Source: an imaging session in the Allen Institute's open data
# A motor cortex that discharges every two seconds, and pauses when the mouse starts to drink

About every two seconds, a patch of this mouse's motor cortex lit up all at once. The flash rose in less than a tenth of a second and appeared at every imaged cell. If a water spout was within reach, the tongue often struck it 0.29 seconds later. Yet when the mouse began to drink, the flashes all but stopped for more than a second.

These events look like the epileptiform discharges known from related transgenic mice. No electrode confirmed that, so "discharge" here means only the sudden, field-wide rise in calcium signal. The session was meant to test whether a population of neurons could operate a brain-computer interface. It also shows a probably over-excitable cortex whose discharges are closely tied in time to an ordinary movement. All measurements come from one session in one animal.

## The circuit and its task

Excitatory neurons in layer 2/3 of motor cortex receive input from sensory cortex and thalamus, excite one another, and drive the deeper neurons that project to the brainstem and spinal cord. Local inhibitory cells normally keep their firing sparse.

The mouse was an 11-month-old female whose excitatory neurons made the calcium indicator GCaMP6s (Slc17a7-Cre; Camk2a-tTA; Ai94). A two-photon microscope followed 74 cells, chosen by the experimenter, 125 micrometres deep in primary motor cortex, at 19 frames per second. Each cell's signal includes light from the surrounding mesh of axons and dendrites, the neuropil. Percentage changes in signal are relative to resting fluorescence.

On each trial a sound cue played, and neural activity then had ten seconds to bring a spout 15 millimetres to the mouth, in about 23 motor steps. A lick released water. The spout stayed in reach until shortly before the next cue, which could come only after the controlling activity had subsided. The main block lasted 24 minutes, and the mouse collected water on 131 of 134 trials.

In the usual version of this task, one neuron moves the spout. Here the whole sample did. The exact rule was not saved, but the spout's movements reveal two teams: 37 "push" cells sped it up and 37 "brake" cells slowed it down. Membership simply alternated down the list of cells, so it was imposed on the circuit. The weighted difference between the teams, called the drive below, predicted spout speed on held-out trials with a correlation of 0.94.

## 1. The tissue discharges as a whole, then needs a second to recover

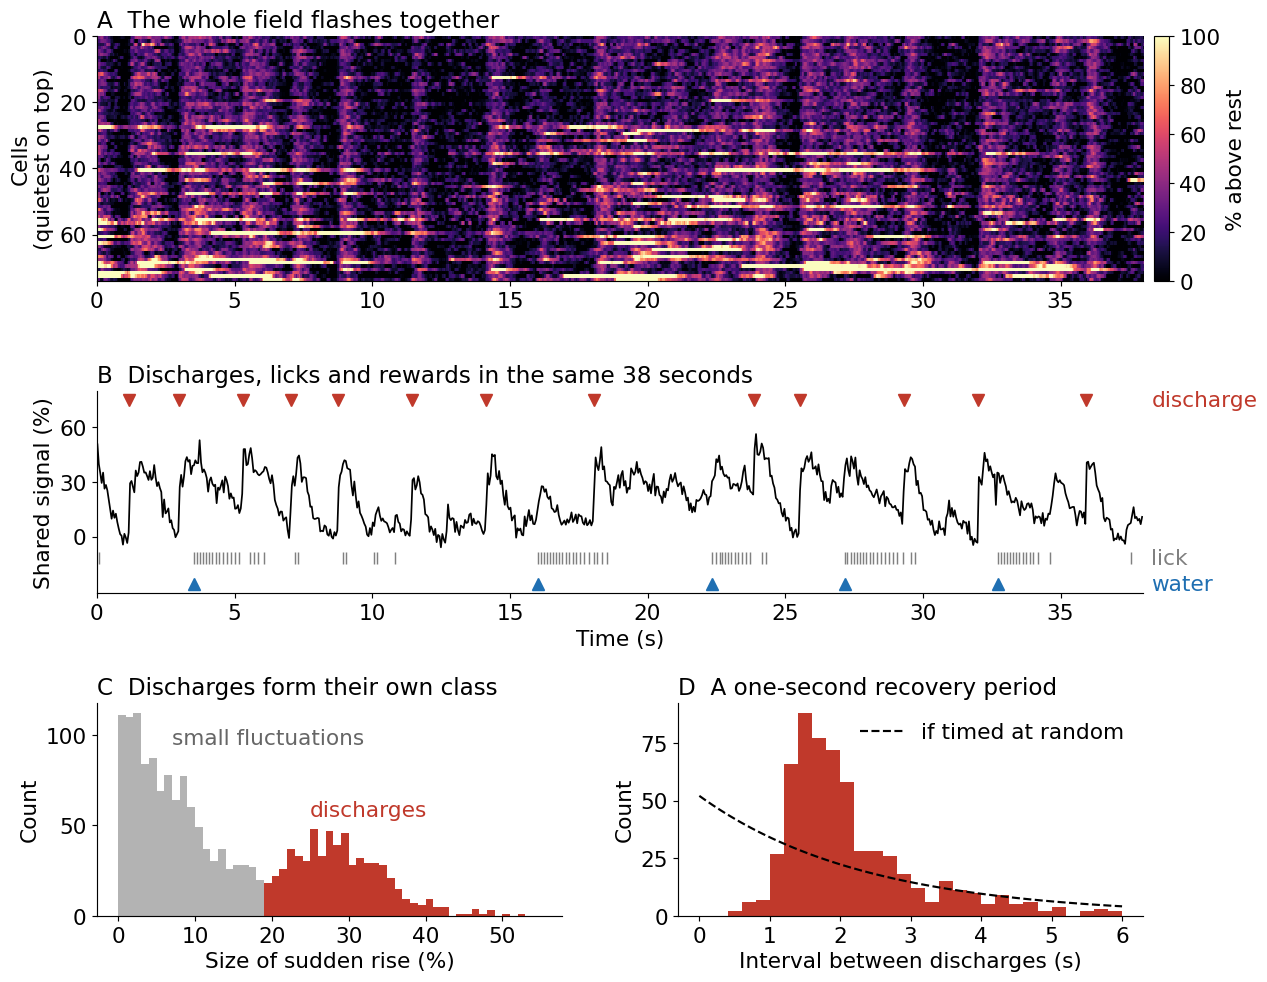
The circuit produced 615 discharges, or 25 per minute. The signal shared across cells jumped by a median of 28% and fell halfway back about 0.7 seconds after onset. These jumps formed their own hump in the distribution of sizes, beyond the smaller background fluctuations (panel C). Every one of the 74 cells showed the jump, with averages from 19% to 41%.

The median interval was 1.9 seconds. Only 2% of intervals were shorter than one second, far fewer than random timing would give (panel D). The chance of a new discharge was close to zero for the first 0.6 seconds and peaked at around two seconds. A longer wait did not build a larger jump: discharges after gaps of more than three seconds measured 26%, from a higher starting level, against 32% after gaps of 1 to 1.5 seconds. This suggests a network that fires fully once it has recovered enough. Slow inhibition, adaptation or depleted synapses could each set the recovery time.

The discharges did not need the interface. They ran at 28 to 30 per minute, at the same size, in two warm-up blocks before the two-team rule was switched on. Their rate held between 24 and 26 per minute across the thirds of the main block. Sideways brain movement does not explain them either, since displacement, sampled about once a second, was about half a micrometre both before and after a discharge. Movement in depth was not measured, but it would hardly brighten every cell and then fade like a calcium signal.

Other work offers a likely identity. Several GCaMP6 mouse lines produce large, brief electrical events resembling the spikes seen between epileptic seizures. They are strongest over motor, somatosensory and frontal cortex, and suppressing the indicator during early life prevented them (eNeuro, 2017, PMC5604087). That study found them mostly in Ai93 mice and only occasionally with Ai94, the indicator line used here, under a different Cre driver. This mouse had also received a cranial window and two injections of unrecorded material seven months earlier, so the transgenes are not the only possible cause. A drowsy slow rhythm is the main alternative identity, but it fits poorly with an animal that typically licked within 0.17 seconds of the spout arriving.

## 2. A few cell bodies respond in a second wave, 0.2 seconds late

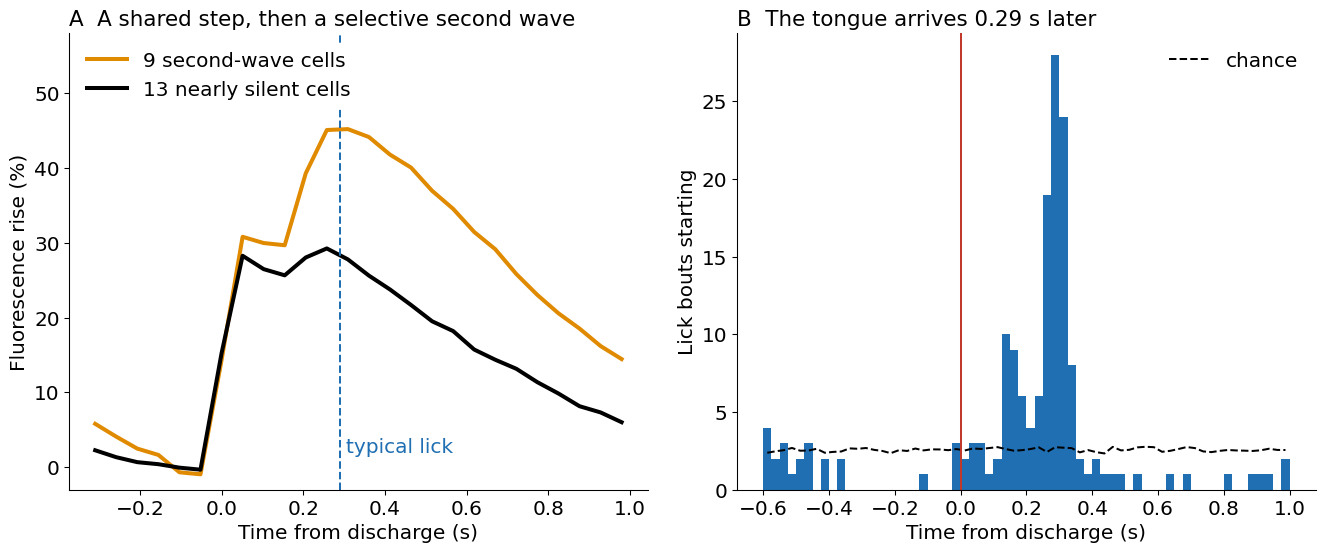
A flash at every cell does not mean that every cell fired. Thirteen cells were nearly silent, with fewer than five large calcium transients of their own in the whole block. They still jumped by 28% at each discharge, close to the 32% of the most active quarter of cells. The first step therefore probably comes mostly from the neuropil, as a volley in the axons and dendrites that surround all the cell bodies. The 2017 study also noted that such events may appear mainly in neuropil.

What followed was selective. The signal held level for about a tenth of a second. Then, between 0.15 and 0.2 seconds after onset, nine cells (12%) began a second rise, adding an average of 5% to 28% beyond the shared signal (panel A). This was a stable property of those cells. Eight could be identified from the first half of the discharges alone, and all eight repeated the response in the second half.

Excitation, a pause and a rebound form a familiar cortical sequence. In healthy mice, brief stimulation of the hand evokes a burst, then suppression, then a rebound that peaks at about 275 milliseconds in a minority of motor cortex neurons. Stimulating parvalbumin inhibitory neurons is enough to produce the suppression and rebound (eLife, 2025, PMC12088680). A reasonable guess is that each discharge recruits strong inhibition, and that the nine cells fire as it lifts. Inhibitory neurons were not imaged here, and sensory feedback from a twitch could also produce a delayed wave.

## 3. The tongue follows the discharge by 0.29 seconds

After finishing its water, the mouse often gave the stationary spout a few more licks. There were 243 such bouts, each starting after at least half a second without contact. Of these, 87 (36%) began in a window just 150 milliseconds wide, centred 0.3 seconds after a discharge. Chance would put about 15 there, and none of 2,000 time-shifted comparisons gave more than 30. The main peak lay at 0.29 seconds, with its middle half between 0.27 and 0.31. A smaller peak came at about 0.15 seconds (panel B above).

When the spout was in reach and the tongue had been at rest, 105 of 168 discharges (63%) were followed by a lick within 0.4 seconds. At comparable moments without a discharge, the figure was 26%. The movement was brief, usually one or two licks.

The discharge does not behave like the normal command to lick. Its first step was the same size, 29%, whether or not a lick followed. Most bouts that earned water, 78 of 114, had no discharge in the preceding half second. The second wave was somewhat more informative, averaging 19% when a lick followed and 14% when none did, although individual cells disagreed on the direction.

The order of events is thus a shared volley, a pause, a rise in a few cells, and tongue contact about a tenth of a second after that. One reading is that the rebound tips an already prepared licking circuit into action. The timing cannot prove this. A source elsewhere in the brain could drive both cortex and tongue, and without video, small jaw movements and licks that missed the spout went unseen.

## 4. The discharges pause for the first 1.4 seconds of drinking

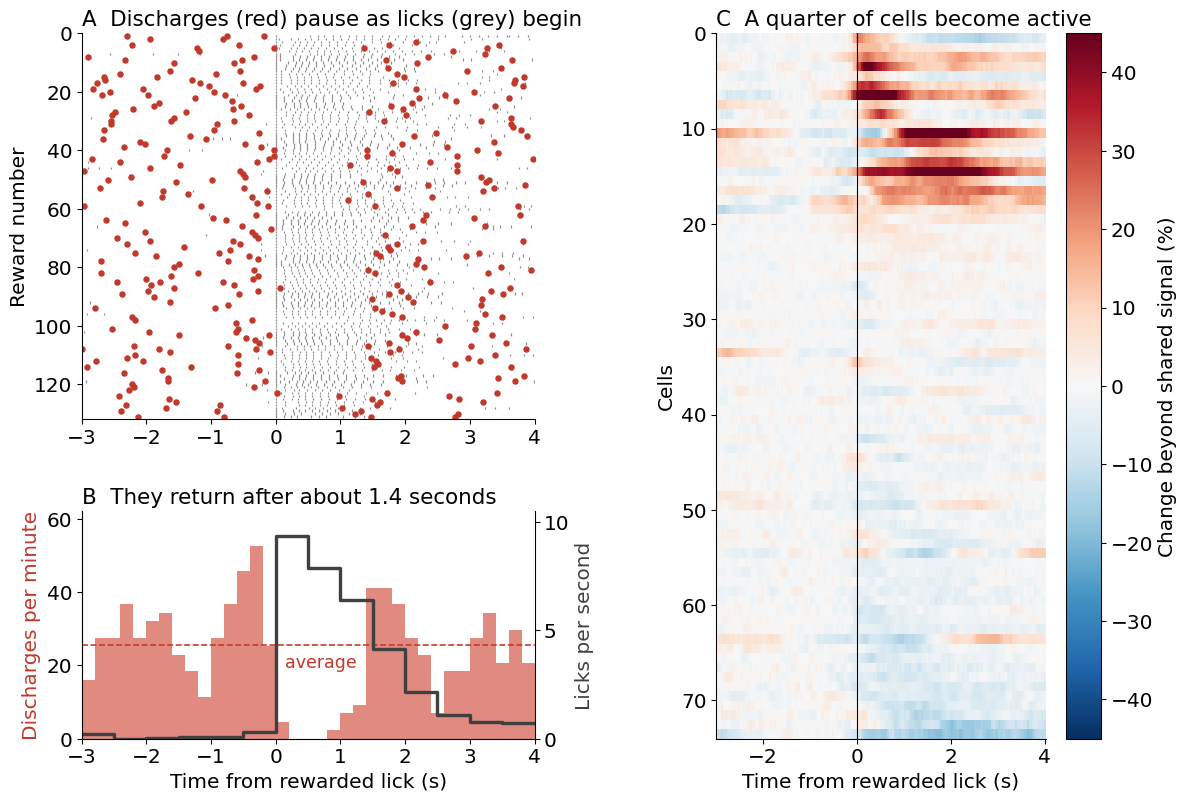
Each reward started a run of licking at 8.5 licks per second, lasting about 1.7 seconds. In the first second of all 131 rewards combined, the cortex discharged 3 times. Its average rate predicts 56, so this is a fall of about 95% (panel A).

The recovery period explains little of the gap. Rewards often came soon after a discharge, but allowing for that only lowers the expected count to about 48. On the 51 rewards with no discharge in the preceding second, the silence was still nearly complete. Nor did the events merely shrink a little: a much looser size criterion found 18 where 73 were expected.

The pause did not always last as long as the drink. Between 1.4 and 2 seconds after the reward, discharges came back at about 40 per minute, whether or not the tongue was still licking rhythmically (panel B). The first one arrived at a median of 2.1 seconds, and on 40 of the 131 rewards it broke into ongoing licking. Tongue movement alone therefore does not keep the cortex from discharging.

A shorter pause needed no fresh water. In the half second after 106 unrewarded bouts began, none of them closely following a discharge, there were 14 discharges where 37 were expected. Discharges also became scarcer in the half second after the cue, with 12 against 28 expected. That moment closely follows the withdrawal of the spout, so either event could be responsible.

The likely explanation is a brief change in cortical state. Movement and arousal are known to desynchronise cortex, through sustained thalamic input, neuromodulators and inhibition. A network held in that state may be unable to gather itself into a single volley. This session cannot separate the start of licking from the arousal that accompanies it. Reward is not protective in every circuit: in the hippocampus of epileptic mice, spikes between seizures can cluster at reward sites (Journal of Neuroscience, 2025, PMC12509503).

## 5. Drinking engages a quarter of the cells, and the cue excites none

The cortex was not idle while the discharges were absent. Even with no discharge nearby, the shared signal rose by about 12% around the rewarded lick. Beyond that shared rise, seventeen cells (23%) became reliably more active (panel C above). They fell into two groups. Nine peaked within 0.7 seconds, at the start of drinking. Eight peaked between 1.4 and 2.9 seconds, as the bout ended. The strongest rose by almost 80%. The early group may carry the start of the movement or tongue contact, and the late group sustained licking, swallowing or stopping. About half of the second-wave cells were among the drinking cells, but the strongest was not, so the two sets overlap only in part.

Suppression was weaker and less certain. About a dozen cells dipped by 5% to 16% relative to the shared signal, but only one or two fell by 5% or more in their uncorrected fluorescence.

There was little clear preparation. Six cells rose in the last 0.3 seconds before the rewarded lick, but all six were push cells. Their activity helped to deliver the spout, so they would appear to anticipate the lick in any case. On rewards with no discharge nearby, only a few still showed a reliable rise.

No cell was reliably excited by the cue. The few that declined after it were late drinking cells, probably still fading from the previous reward. In all, 42 cells (57%) showed no reliable change around the cue, the first lick or the reward.

## 6. The opposing teams nearly cancel the discharge and leave a few cells in charge

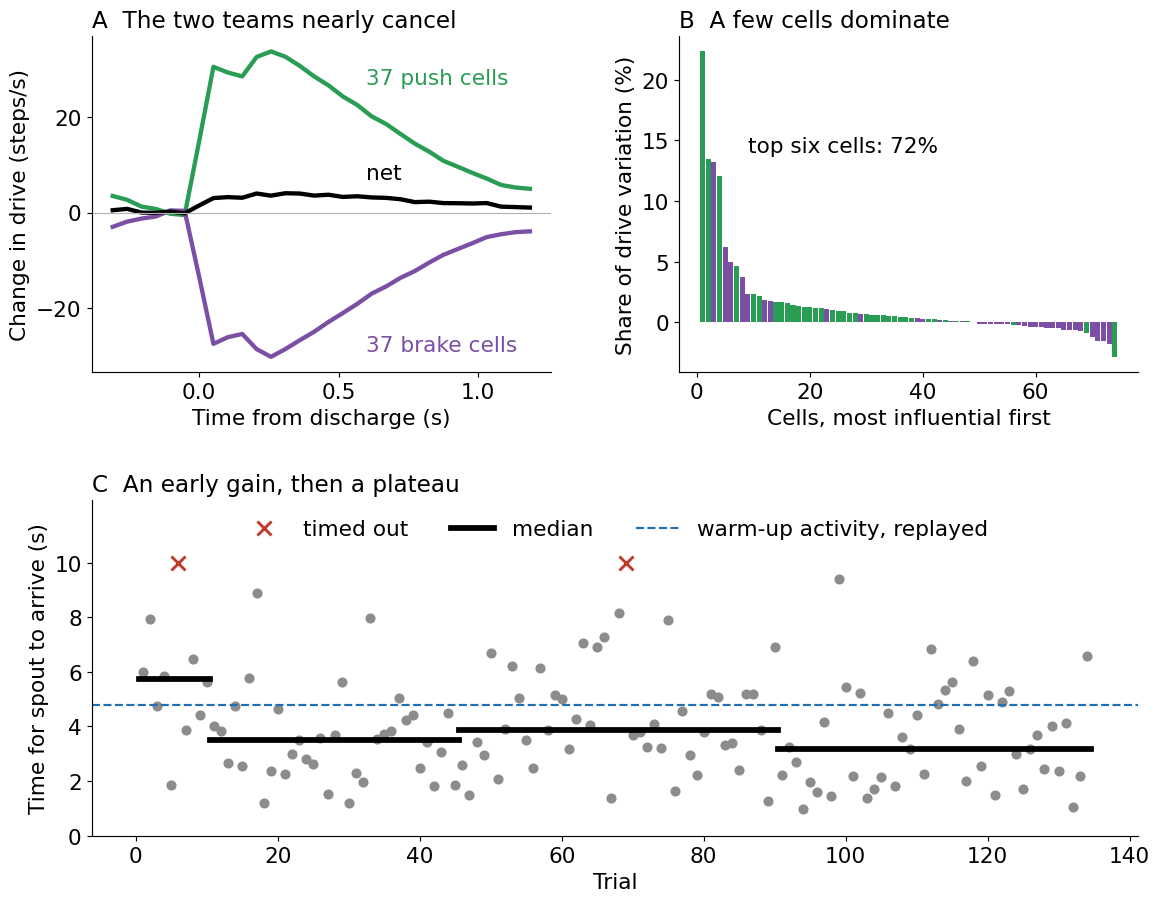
An interface that summed these cells would have been dominated by the discharges. Each one raised the push team's contribution by the equivalent of 30 motor steps per second, more than the spout's top speed. The brake team opposed it with 27, cancelling 90% (panel A). The two teams' summed signals had a correlation of 0.91, whereas the drive had a correlation of only 0.14 with the shared signal.

The remainder still mattered. The spout sped up from 5.0 to 7.3 steps per second after a discharge. Its arrival was preceded by a discharge, 0.1 to 0.6 seconds earlier, on 53 trials against 28 expected. These kicks shortened the trip but were not essential. Replaying the session with the discharges subtracted lengthened the median travel time by about 0.6 seconds, and the spout still arrived in time on 96% of trials.

With the shared signal largely cancelled, control fell to cells with large transients of their own. Six cells, three on each team, accounted for 72% of the variation in drive across the block once frame-to-frame noise was averaged out, and the leading cell for 22% (panel B). This partly reflects the rule, which gave brighter cells more weight. It also reflects how unequal these layer 2/3 cells were: they produced anywhere from none to more than a hundred large transients, with a median of about 28. A readout of 74 cells was in practice mostly a readout of a handful.

## 7. The spout got faster, but the teams did not separate

Median travel time fell from 5.7 seconds in the first ten trials to 3.6 seconds afterwards (panel C). It then showed no further trend, even though the water valve opened for half as long again from trial 46. In the single-neuron task, mice learn within minutes through sparse changes centred on the controlling cell (bioRxiv preprint, 2026, PMC12991118). The early gain here could be something similar, but the evidence for learned control is weak.

The rule was easy from the outset. Eighty seconds of warm-up activity, replayed through it, would have delivered the spout in time from 94% of starting points, in a median of 4.8 seconds. Resting fluorescence also crept up by 12% during the block. Removing each cell's slow changes, which could be drift or sustained firing, shrank the early gain from about two seconds to about one or less, within the scatter between trials.

The teams did not move apart. From the first third of trials to the last, the typical push cell brightened by 7.5% and the typical brake cell by 7.4%. Only 35 of 74 cells changed their own activity in the helpful direction, and the teams were no more distinct across the early gain itself. The cue did not summon extra drive either. Moments with a similar recent history of activity but no cue would have delivered the spout in 3.4 seconds, against 3.6 after real cues. The drive was about twice as strong during drinking, when it was useless, as during the approach, although trials by design end on high drive.

The simplest account is that ongoing activity carried the spout, helped by an early shift in which a few push cells brightened and a few brake cells dimmed. That shift could reflect fast learning, drift, or just a mouse becoming engaged once water began to flow.

## What this cortex shows

Two modes of activity shared the same tissue. Between drinks, the network repeatedly produced a shared volley, followed by a late response in a few cells and often a lick. As drinking began, the volleys paused for about 1.4 seconds and a specific quarter of the cells became active. The timing of both is firmly measured in this mouse. The epileptiform identity of the volleys is an inference from other work, and the inhibitory rebound is a hypothesis. These numbers should not be taken as typical of healthy motor cortex. They also show that a 98% success rate on an easy task can coexist with a cortex that discharges 25 times a minute.

